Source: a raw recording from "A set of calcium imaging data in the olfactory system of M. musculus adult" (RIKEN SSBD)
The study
In vivo two-photon GCaMP imaging at several levels of the adult mouse olfactory system, from sensory neuron cell bodies to mitral/tufted cells, comparing activity during nasal airflow and during odors.

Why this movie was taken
It is one of many recordings, here field posterior3, trial 4, airflow rate 100 (probably mL/min); the same field was also recorded at rates 50, 200 and 300. It films olfactory sensory neuron axon terminals in olfactory bulb glomeruli. GCaMP (variant not recorded) brightens when calcium rises. Both panels show the same 509 x 509 µm field, 1.99 µm per pixel. Left: fluorescence, fixed contrast, lightly smoothed. Right: dF/F against the mean of 0-9 s, 4 µm blur: black no change, red +12%, yellow +32%, white +60% or more, blue -10%, cyan -20%. 104 frames, 0.429 s apart, 3-frame running mean, 0.0 to 44.2 s of a 45 s recording. Stimulus times are not recorded; an onset near 13 s is only inferred from sampled trials of the series. No motion or bleaching correction; detector offset not subtracted. The scan cannot resolve sniffs, and fast flicker or banding may be aliasing. It was not chosen for its content and may be uneventful.

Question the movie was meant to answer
Does the calcium signal in the sensory axon terminals change during nasal airflow, and if so where and when?

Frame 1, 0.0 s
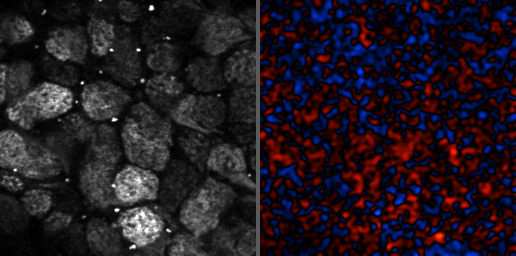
The tissue is the glomerular layer of the olfactory bulb, where each rounded compartment is a glomerulus, a ball of sensory axon terminals. In mice, axons from sensory neurons sharing one odorant receptor converge on the same few glomeruli and release glutamate onto mitral, tufted and periglomerular cells. Spikes arriving from the nose open presynaptic calcium channels, so GCaMP here reports input to the bulb. The labelled axons fill several dozen glomeruli, some with tapering tails that are probably axon bundles entering them. The dark gaps between are probably unlabelled juxtaglomerular cells and vessels.

Airflow can excite these neurons without added odor: in other work many respond to mechanical pressure through the same cAMP cascade that odorants use. The test is whether flow at rate 100, low in this series, raises terminal calcium, and in which glomeruli.

For now the terminals are at baseline. The dF/F map shows only fine mottling that ignores glomerular borders, with a weak positive lean across the middle that could be breathing-linked activity or scan banding. Two neighbouring glomeruli are the brightest at rest, but this may reflect GCaMP level, axon density or focal depth as much as resting calcium.

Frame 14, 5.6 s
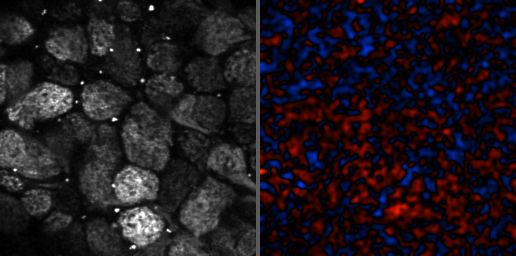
The sensory terminals stay at rest: no glomerulus brightens or dims as a unit, so there is no sign yet of a receptor-specific volley arriving from the nose. If one receptor's axons fired together, calcium should rise across their whole glomerulus and stop at its border. Instead, weak positive and negative patches, mostly around 10% or less, form and vanish within a second or so and run across glomeruli and gaps alike.

The positive lean noted across the middle was not a fixed feature. It spreads upward by 1.7 s, gives way to a slightly negative field by 3.9 s, and returns lower down by 5.6 s. Breathing-linked input shared by many glomeruli, aliased by the slow scan, could do this, but so could pulsation of the tissue or scan banding. The strongest patch at 5.6 s lies at the junction between the two brightest glomeruli, where a tiny tissue shift is as likely as calcium entry.

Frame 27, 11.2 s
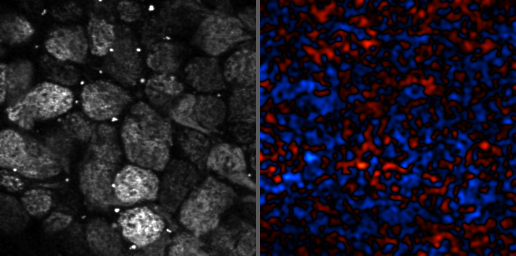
The sensory terminals are still at rest, and up to 11.2 s no glomerulus has filled with calcium as a unit. The lower-field positive lean fades by 7.3 s and much of that region is weakly negative by 8.6 s, so shared input, if any, waxes and wanes rather than builds.

The sharpest change is a thin positive strip along the upper rim of one of the two brightest glomeruli at 10.3 and 11.2 s. Axons of one receptor type branch throughout their glomerulus, so a volley should fill its interior. A rim signal fits a small tissue displacement better, as did the earlier patch between this pair, which is gone by 7.3 s.

Two glomeruli hint at weak dimming: a large one beside the bright pair at 8.6 s and, less cleanly, the bright elongated one at 7.3 and 11.2 s. A brief lull in spontaneous or breathing-driven firing could lower terminal calcium, but the dips are near flicker level and a focus shift could mimic them.

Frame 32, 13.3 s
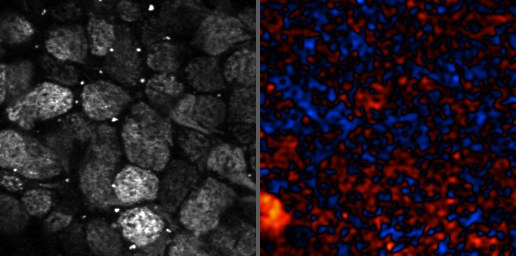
The sensory axons of one glomerulus have just fired together, the first event here that looks like a receptor-specific volley from the nose. A glomerulus at the field's lower left edge, dim at rest, is unchanged through 12.9 s, then at 13.3 s rises about 15-20% across its visible area and stops at its border. Motion would favor a rim, so calcium entry into many terminals of presumably one receptor type is the better reading. The 3-frame averaging probably dilutes this first step, so the true rise may be larger.

The timing fits the inferred onset near 13 s. Flow probably excited a particularly sensitive receptor population, mechanically or through trace odor in the air; this movie cannot separate them. Resting brightness did not predict the response: the bright pair shows no comparable filling.

The rest of the lower field leans weakly positive, including the large glomerulus above the active one, but this is still within earlier flicker.

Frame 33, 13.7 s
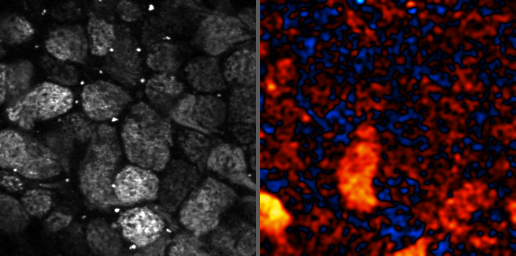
The sensory input is spreading to more receptor populations. The elongated, dim glomerulus beside the upper of the bright pair, near baseline at 13.3 s, now fills to roughly 10-20%, strongest in its lower part, and its signal stops where the bright neighbour begins. That neighbour barely changes and the other of the pair is flat to slightly negative, so the axon terminals are responding by receptor type rather than the whole tissue brightening.

The first responder climbs to about 30%, although frame averaging stretches the rise. A glomerulus cut by the bottom edge reaches nearly 20% and a small one at the right edge about 12%, while a large glomerulus at lower right rises more weakly and patchily, to about 8%. Most glomeruli stay near flicker, including the one above the first responder.

The graded strengths probably reflect differing sensitivity to the flow or to trace odor. The lag could be true latency or weaker input crossing the noise later; scan order alone is unlikely, since the lower-right glomerulus shares scan lines with the first if lines run across the field.

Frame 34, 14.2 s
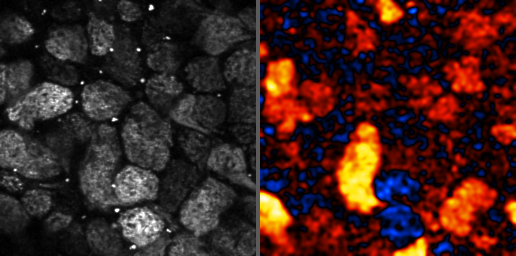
The axon terminals of many more receptor types are now taking up calcium, while the brightest resting pair starts the opposite way. The elongated dim glomerulus climbs to roughly 30-40%, nearly matching the first responder, whose rise is slowing. The lower-right glomerulus, patchy before, now fills to nearly 20%, and the one at the bottom edge passes 30%. New responders include a glomerulus at the left edge and a small one at the top, both near 25%, and, more weakly, several at upper right. The bright elongated glomerulus rises unevenly: its two ends differ and a weaker seam divides them, so it may be two abutting glomeruli.

The bright pair dips by about 4-5%, each largely as a unit, right beside the strongly rising neighbour. That is small but beyond the drift of a whole glomerulus before onset, so a local loss of calcium is more likely than flicker, though a focus shift is not excluded. Less spontaneous firing in the nose could cause it, as could presynaptic inhibition: in other work, GABA spilling from periglomerular cells acts on GABA-B receptors that curb calcium channels in these terminals [PMC13223235], and dopamine from short-axon cells inhibits them through D2 receptors [PMC7304284]. This movie cannot tell which.

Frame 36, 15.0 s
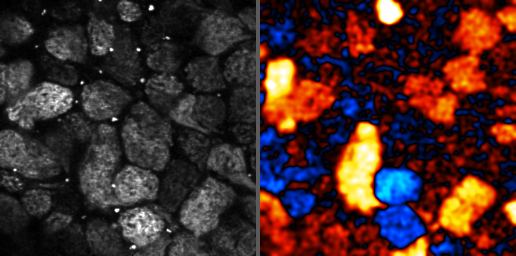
The axon terminals are now splitting by time course as well as by sign. The first responder is already losing calcium, falling from nearly 40% to about 13% by 15.0 s while most others climb. Its input has probably dropped sharply, perhaps through adaptation of transduction in the cilia or presynaptic inhibition. The small top glomerulus keeps accelerating to 60% or more, the left-edge one reaches about 50% and the lower-right one nearly 30%, and the elongated dim one levels off a little above 40% after 14.6 s. Such different courses under one stimulus suggest that each receptor population has its own gain, latency and adaptation.

The dimming deepens steadily, to about 15% in the upper of the bright pair and 8% in the lower, and a small, dimmer glomerulus near the first responder joins at about 6%. Filled to their borders, these dips now look like real calcium loss, implying that these terminals were active at rest; focus shift is less likely but not excluded.

The bright elongated glomerulus now fills more evenly, weakening my suggestion that it is two.

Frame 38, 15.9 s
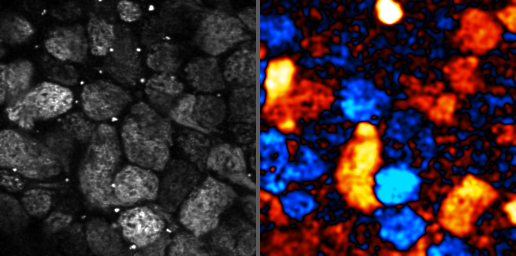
The balance is tipping from excitation to suppression as more sensory terminals fall below resting calcium. The glomerulus just above the elongated dim one goes from a small negative patch to about 10-15% down nearly throughout, starting in its lower part. The large glomerulus above the first responder and one at upper left also drop by about 10%, and the upper of the bright pair reaches about 20%.

These dips emerge about a second after the pair began dimming, so suppression also varies in latency. Presynaptic inhibition recruited by active neighbours could do this, but so could receptor-specific loss of resting firing. Some dips are patchy, leaving room for a small focus shift.

Excitation is waning at different rates. The first responder is almost back to baseline, a bottom-edge responder has largely faded, and the elongated one slips to about 40%, while weak upper-left rises fade. The left-edge glomerulus declines little and the small top one stays at 60% or more, so its input probably continues, though saturation of the map could hide a partial fall.

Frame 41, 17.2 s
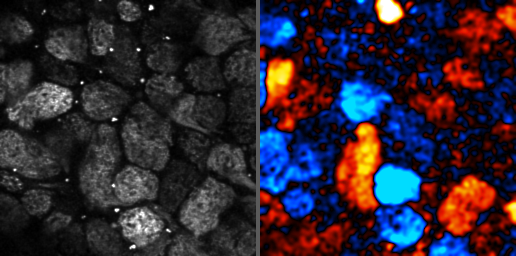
Excitation is now draining out of most responding sensory terminals while suppression deepens in others. The lower-right glomerulus falls from about 30-35% to 15-20%, the elongated dim one from about 40% to 25-30%, and the upper-right ones turn weak and patchy. These gradual declines suggest input tapering through adaptation or presynaptic inhibition, though slow calcium clearance and GCaMP kinetics also contribute. The small top glomerulus stays at 60% or more, so its axons are probably still driven.

The upper of the bright pair passes 20% down out to its borders, now off the map's scale. The glomerulus above the elongated one reaches 15-20%, and the large one between it and the pair joins faintly at about 5%. Dips that grow as excitation fades do not fit inhibition tightly following its neighbours, but slow GABA-B or dopamine action could outlast its trigger, and lost resting firing fits equally well.

The elongated glomerulus fades first along the flank away from the suppressed neighbour, arguing against inhibition simply spilling across their border.

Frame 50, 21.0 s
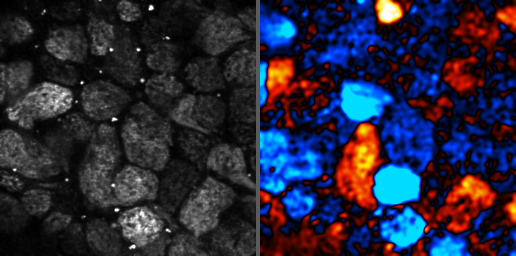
The sensory terminals have entered a slow phase: no large new excitation appears, while suppression keeps deepening. The glomerulus above the elongated dim one falls past 20% over most of its area, leaving only its upper-right flank shallower, and the lower of the bright pair reaches about 15-20%. The upper-left glomerulus and one cut by the bottom edge have sunk to about 16-18%, and the large glomerulus between the deeply suppressed ones, faint before, is now down about 6% almost to its borders. An upper glomerulus that was weakly excited, by about 12% near 14.6 s, has crossed to about 7% below rest, so one receptor population can be first driven and then suppressed. Calcium falling over seconds, after excitation began in under a second, suggests a lasting drop in firing or slow presynaptic inhibition; the movie still cannot separate them.

Excited terminals decline unevenly. The left-edge glomerulus slips to about 20%, the lower-right one keeps signal mainly in its upper part, and the elongated one holds nearly 20%. The small top one, no longer clipped, has lost about a quarter of its rise since 17.2 s but is still near 55%, so flow is probably still on and the declines reflect adaptation or inhibition.

Diffuse dips outside glomeruli could include uncorrected bleaching, which would not explain the deep, sharply bordered ones.

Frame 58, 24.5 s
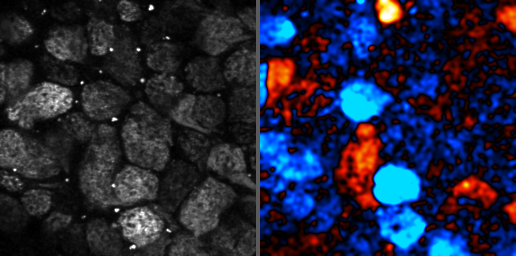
The long plateau has just broken: the driven terminals all begin losing calcium together, the first sign that the airflow has stopped or dropped. From 21.0 to 23.6 s excitation mostly holds, with the left-edge glomerulus even regaining a little, to about 22-25%, and the elongated and small top ones nearly level. Then, from about 24.0 s, the left-edge one slips to about 16%, the elongated one to about 10%, the lower-right one to a faint patch in its upper part, and the core of the top one from about 60% to just under 50%. The field outside the glomeruli falls by only about 1%, so a shared fluctuation does not explain the drop, and adaptation would not strike every population at once.

Suppression has largely stopped deepening. The upper of the bright pair stays beyond 20% down, and the glomerulus above the elongated one stays near 20%, as if these axons had settled at a new, lower rate of firing or calcium entry. The lower of the pair and the small one near the first responder are shallower by about 2% in the last frames, so their release may be starting. The upper glomerulus that was first excited sinks to about 11% below rest, completing its reversal.

The large glomerulus between the suppressed ones loses its outline and turns patchy, so its faint dip is less secure than I suggested.

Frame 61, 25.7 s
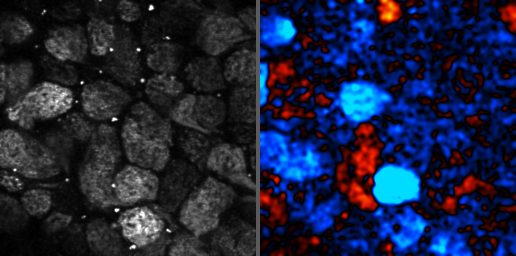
The driven and the suppressed terminals are now relaxing toward baseline together, which strengthens the reading that the airflow stopped or dropped at about 24 s. The small top glomerulus, the most persistent responder, falls from nearly 50% to about 20% in its core, having lost about half of its rise by 25.3 s. The left-edge and elongated ones drop to roughly 5-7%, and the lower-right one is back at baseline apart from a patch.

Over the same second, calcium returns in suppressed axons: the lower of the bright pair shrinks to about 10% down and the small one near the first responder to about 3%, while the glomerulus above the elongated one eases to about 18% and loses its solid core. The upper of the pair is still clipped on the map, but its fluorescence has begun to climb. Opposite changes at once do not fit bleaching or a field-wide shift, and support a common dependence on flow, whether through lost resting firing or presynaptic inhibition. Release is staggered, and the upper-left glomerulus has barely begun.

The first responder moves from baseline to about 4%. This could be the start of an offset response, but it is still small.

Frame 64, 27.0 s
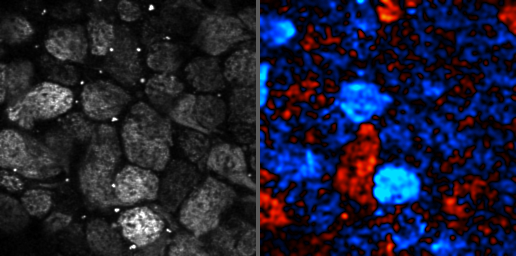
Calcium is climbing back in the suppressed sensory terminals. The upper of the bright pair, clipped through 26.2 s, frays at its edge and by 27.0 s is mottled at about 17-18% down. The glomerulus above the elongated one eases to about 12-13%, the large one above the first responder to about 4-9%, and the lower of the pair is nearly at flicker. Firing or calcium entry is probably returning as flow ends. The upper-left glomerulus recovers only from about 16% to 13%, so release is not uniform.

Excitation no longer simply drains. The small top glomerulus slips to about 10% and the left-edge one reaches baseline, but the first responder's faint rise grows steadily to about 8% and fills its visible area, making an offset response more credible. The elongated glomerulus stops falling, near 7%, and regains a little signal on the flank that faded first. Release from presynaptic inhibition or renewed firing at flow offset could do this, though a field-wide drift upward of about 1% contributes a little.

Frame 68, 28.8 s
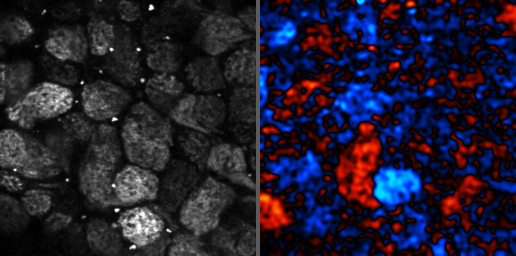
The suppressed sensory axons keep regaining calcium, each population at its own pace. The glomerulus above the elongated dim one recovers fastest, from about 12-13% down to roughly 8%, and loses its solid outline. The upper of the bright pair eases to about 14% but is still filled to its border. The upper-left glomerulus, slow until now, shrinks and lightens to about 10-11%. Recovery over seconds is slower than the main loss of excitation at the presumed offset, so resting firing probably returns gradually or presynaptic inhibition lingers.

Among the driven terminals, the small top glomerulus sinks to about 5%, as expected if its input has ended. The first responder does the opposite: it keeps climbing, from about 8% to 12%, while the elongated one holds level near 8%. A slow climb that outlasts the other populations' decay does not look like calcium clearance, and suggests renewed input or gradual relief from inhibition. A firing burst confined to the offset would probably be fading by now.

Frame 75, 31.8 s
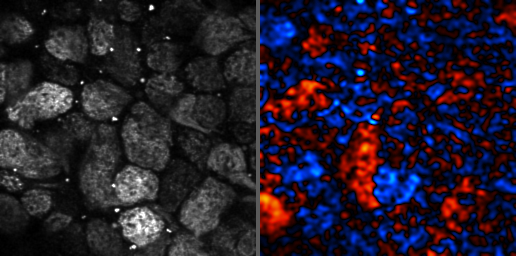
The suppressed sensory axons keep regaining calcium, while a few once-excited populations stay above rest, so release and excitation are not mirror images. The upper of the bright pair rises steadily from about 14% down to roughly 8% and turns patchy. The glomerulus above the elongated dim one returns almost to flicker, consistent with resting firing resuming or presynaptic inhibition lifting. The large glomerulus above the first responder lags in part: its end nearer the elongated glomerulus is still about 6% down, while the other end is back at rest.

The first responder reaches about 14%, and the elongated one stays near 8% with its outer flank weakening. More than seven seconds after the presumed offset, simple calcium clearance is unlikely, so these axons are probably firing above their earlier rate, perhaps from lingering odor or flow, or transmitting with less inhibition.

The bright elongated glomerulus gains signal, first along its upper rim and then more widely, to about 7%. This could be renewed input, but a paired rise and dip at a bright speck above the elongated dim one suggests a slight tissue shift, so I trust it less.

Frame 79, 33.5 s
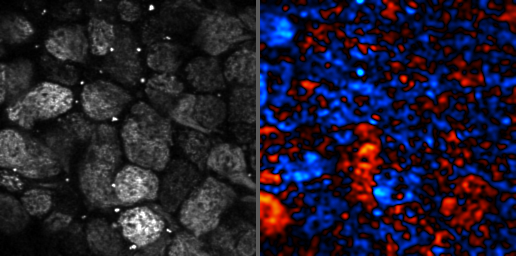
Most sensory terminals are settling near resting calcium, leaving a few populations with persistent offsets. The upper of the bright pair keeps recovering: its interior is almost at flicker by 33.5 s, and the remaining dip of about 10% lies along the side facing the elongated dim glomerulus. Resting firing has probably nearly returned, or presynaptic inhibition has nearly lifted. The upper-left glomerulus and one end of the large one above the first responder have stalled about 7-13% down, so suppression may outlast the presumed offset unevenly, though bleaching or tissue drift could add to such shallow dips.

The first responder holds at about 14-15%, its highest level since the presumed offset, and the elongated dim one keeps about 8% in its upper half while its lower end thins, so input probably continues in both. The lower-right glomerulus shows a weak signal of about 4% that roughly follows its outline, close to flicker.

The bright elongated glomerulus loses its late rise within about two seconds, keeping only a rim patch. The paired rise and dip at the nearby speck also weakens, though later, so a small tissue shift probably contributed, but brief input remains possible.

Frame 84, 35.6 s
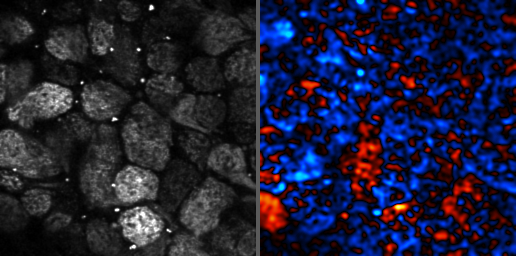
The sensory terminals are drifting back toward rest, and no population is newly recruited. The elongated dim glomerulus loses signal gradually, from about 7% to roughly 4-5%, most of what remains lying in its upper and middle parts, so the input I thought was continuing is now probably waning. The first responder slips only slightly and still fills its visible area at about 13%, which makes it the most persistent population. The lower-right glomerulus stays patchy and near flicker.

Suppression is lifting unevenly. The dip left in the upper of the bright pair shrinks to small patches facing the elongated glomerulus, whereas the upper-left one and the large one above the first responder remain about 10% down in places. Lingering inhibition, reduced resting firing or bleaching could explain these.

The strongest new change, a thin strip growing to nearly 50% at its core on the upper rim of the lower bright glomerulus, leaves the interior unfilled. It recalls the earlier rim signal and again fits slight tissue displacement better than a receptor-specific volley.

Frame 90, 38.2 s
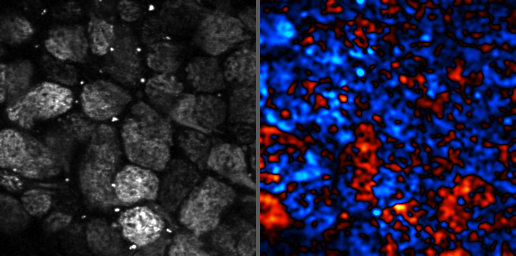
The sensory terminals remain close to rest, with no clear new input. The lower-right glomerulus edges up from about 2% to 4%, a little more in its upper part, and its patches roughly trace its outline by 38.2 s. It was driven earlier, so weak spontaneous or breathing-linked firing is possible, but the change is close to flicker and a focus change could produce it. The first responder slips slightly further, to about 12%, so its input is probably waning slowly. The elongated dim glomerulus keeps about 8% along its inner side while its outer flank is back at rest, so the decline I described there has paused.

The large glomerulus above the first responder now rises along its upper rim while its lower part stays about 8% down, more in patches. With the persistent rim strip on the lower bright glomerulus and a new dip-and-rise pair where the bright elongated one meets its neighbour, this points to slight tissue displacement and weakens my reading of that dip as lingering suppression. The upper-left dip is still about 13%, where drift, bleaching or reduced firing remain possible.

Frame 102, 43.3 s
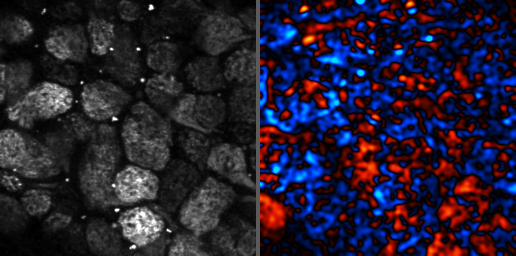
Most sensory terminals are near rest as the recording ends, but the first responder still carries a sustained calcium offset. It holds about 11-12% across its visible area, so its slow decline has nearly levelled. Axons of that receptor type are probably still firing above their earlier rate or releasing from inhibition, though a slow focus change could mimic this. The lower-right glomerulus touches about 6% near 39 s and then returns to 3-4%, too small to call input. The elongated dim one retains only about 5-6% along its inner side.

A glomerulus at the bottom edge that had been suppressed now sits about 5-10% above rest. A rebound in firing is possible, but it is cut by the field edge, where a small shift matters most. The rim strip on the lower bright glomerulus fades while new thin streaks and paired rise-dip specks appear at the top, as expected if the tissue shifts slightly. The upper-left dip shrinks at the same time, so its easing need not be calcium recovery. Suppression in the upper bright glomerulus survives only as a patch facing the elongated one.

Overall, probable flow raised calcium in some receptor populations and lowered it in others.

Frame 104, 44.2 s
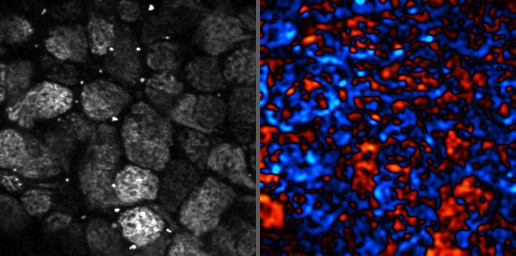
The sensory terminals barely change in the last second, and no new population is recruited. The first responder still fills its visible area at about 11%, and the elongated dim glomerulus keeps about 5% along its inner side. The first responder holds above rest some 20 s after the presumed offset, far too long for calcium clearance, so weak continuing input or lasting relief from inhibition is likely unless focus has drifted; the elongated one is now too close to rest to tell.

The lower-right glomerulus stays near 5%, its patches joining over much of its area by 44.2 s. That is close to flicker, and frame averaging makes successive frames share data, so it is weak evidence for fluctuating input. The suppressed glomerulus at the bottom edge remains about 10% above rest, where displacement is as likely as rebound firing.

The small dip left in the upper bright glomerulus thins further, consistent with resting activity being nearly restored. The paired rise and dip at the speck above the elongated glomerulus persists, so slight tissue displacement still limits how far these small late offsets can be read as firing.

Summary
Sensory axons sharing one odorant receptor converge on a glomerulus, so presynaptic GCaMP reports receptor-specific input from the nose. Until 12.9 s no glomerulus changed convincingly as a unit. At 13.3 s a lower-left glomerulus filled with calcium, and by 14.2 s many others had joined, including the elongated dim glomerulus and a small one at the top. The first responder peaked near 38% at 14.2 s and was nearly back to baseline by 15.9 s. Most others declined over seconds and then held a plateau, and the top one kept about 50-60% until 24.0 s.

From about 14 s, calcium fell in the bright pair and later in other glomeruli, passing 20% down in two before levelling off. One upper glomerulus was first excited and then suppressed. From about 24.0 s all driven populations fell together, and between 24.5 and 25.7 s suppression began to lift, probably because flow stopped. Most terminals then returned toward rest, but the first responder rose again to about 14% and was still about 11% up at 44.2 s. Percentages are probably underestimates, because detector offset was not removed.

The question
The movie answers yes for the terminals, less directly for the cause. Calcium changes in both directions, glomerulus by glomerulus. The frames from 13.3 to 14.2 s show excitation within glomerular borders, those from 15.0 to 23.6 s show suppression beside excited neighbours, and those from 24.0 to 28.8 s show both relaxing. Opposite signs in adjacent glomeruli rule out a uniform brightness change.

No stimulus times are recorded, so the link to airflow is inferred, but it is stronger than one trial allows. In two more trials at rate 100 and one each at 50 and 300, the same glomerulus responds first at 13.3 s, the same ones brighten or dim with few exceptions, and relaxation starts near 24-25 s. The lower-right glomerulus responds more strongly at higher rates. In other work airflow excites sensory axons in about half of glomeruli, by receptor type [PMC13116878]. Mechanical drive still cannot be separated from trace odor or altered breathing. Small late offsets are less secure because slight tissue displacement appears by then.

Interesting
1. The brightest resting pair and several moderately bright glomeruli were suppressed, while most dim ones were excited. Suppressed axons may have high resting activity that flow interrupts. Confidence is high for the dimming, which recurs across trials, and low to moderate for the rule, since the bright elongated glomerulus was excited and brightness also reflects GCaMP level. In other work plugging a nostril lowers resting glomerular calcium [PMC13116878], so doing this here should dim these glomeruli most; GABA-B and D2 antagonists would test presynaptic inhibition.

2. Excited populations had different time courses: the first responder was transient and the top one sustained. This could reflect receptor-specific gain and adaptation, or different presynaptic inhibition. The first responder stayed excited in the trial at rate 50 but fell below rest in the one at 300, so its decline seems to depend on flow rather than being a fixed decay. More trials across rates, with and without those antagonists, and imaging the neurons' cell bodies would separate adaptation in the nose from inhibition in the bulb.

3. The first responder rose slowly after the presumed offset and stayed up, suggesting relief from inhibition or lingering input. Confidence is moderate: the same slow rise, to about 10-14%, recurs in both other trials at rate 100, which focus drift would not do. By contrast, the upper-left dip that lingers here largely recovers in those trials, so drift may contribute to it. Logged flow, a calcium-insensitive red reference and odor-filtered air would test these readings.

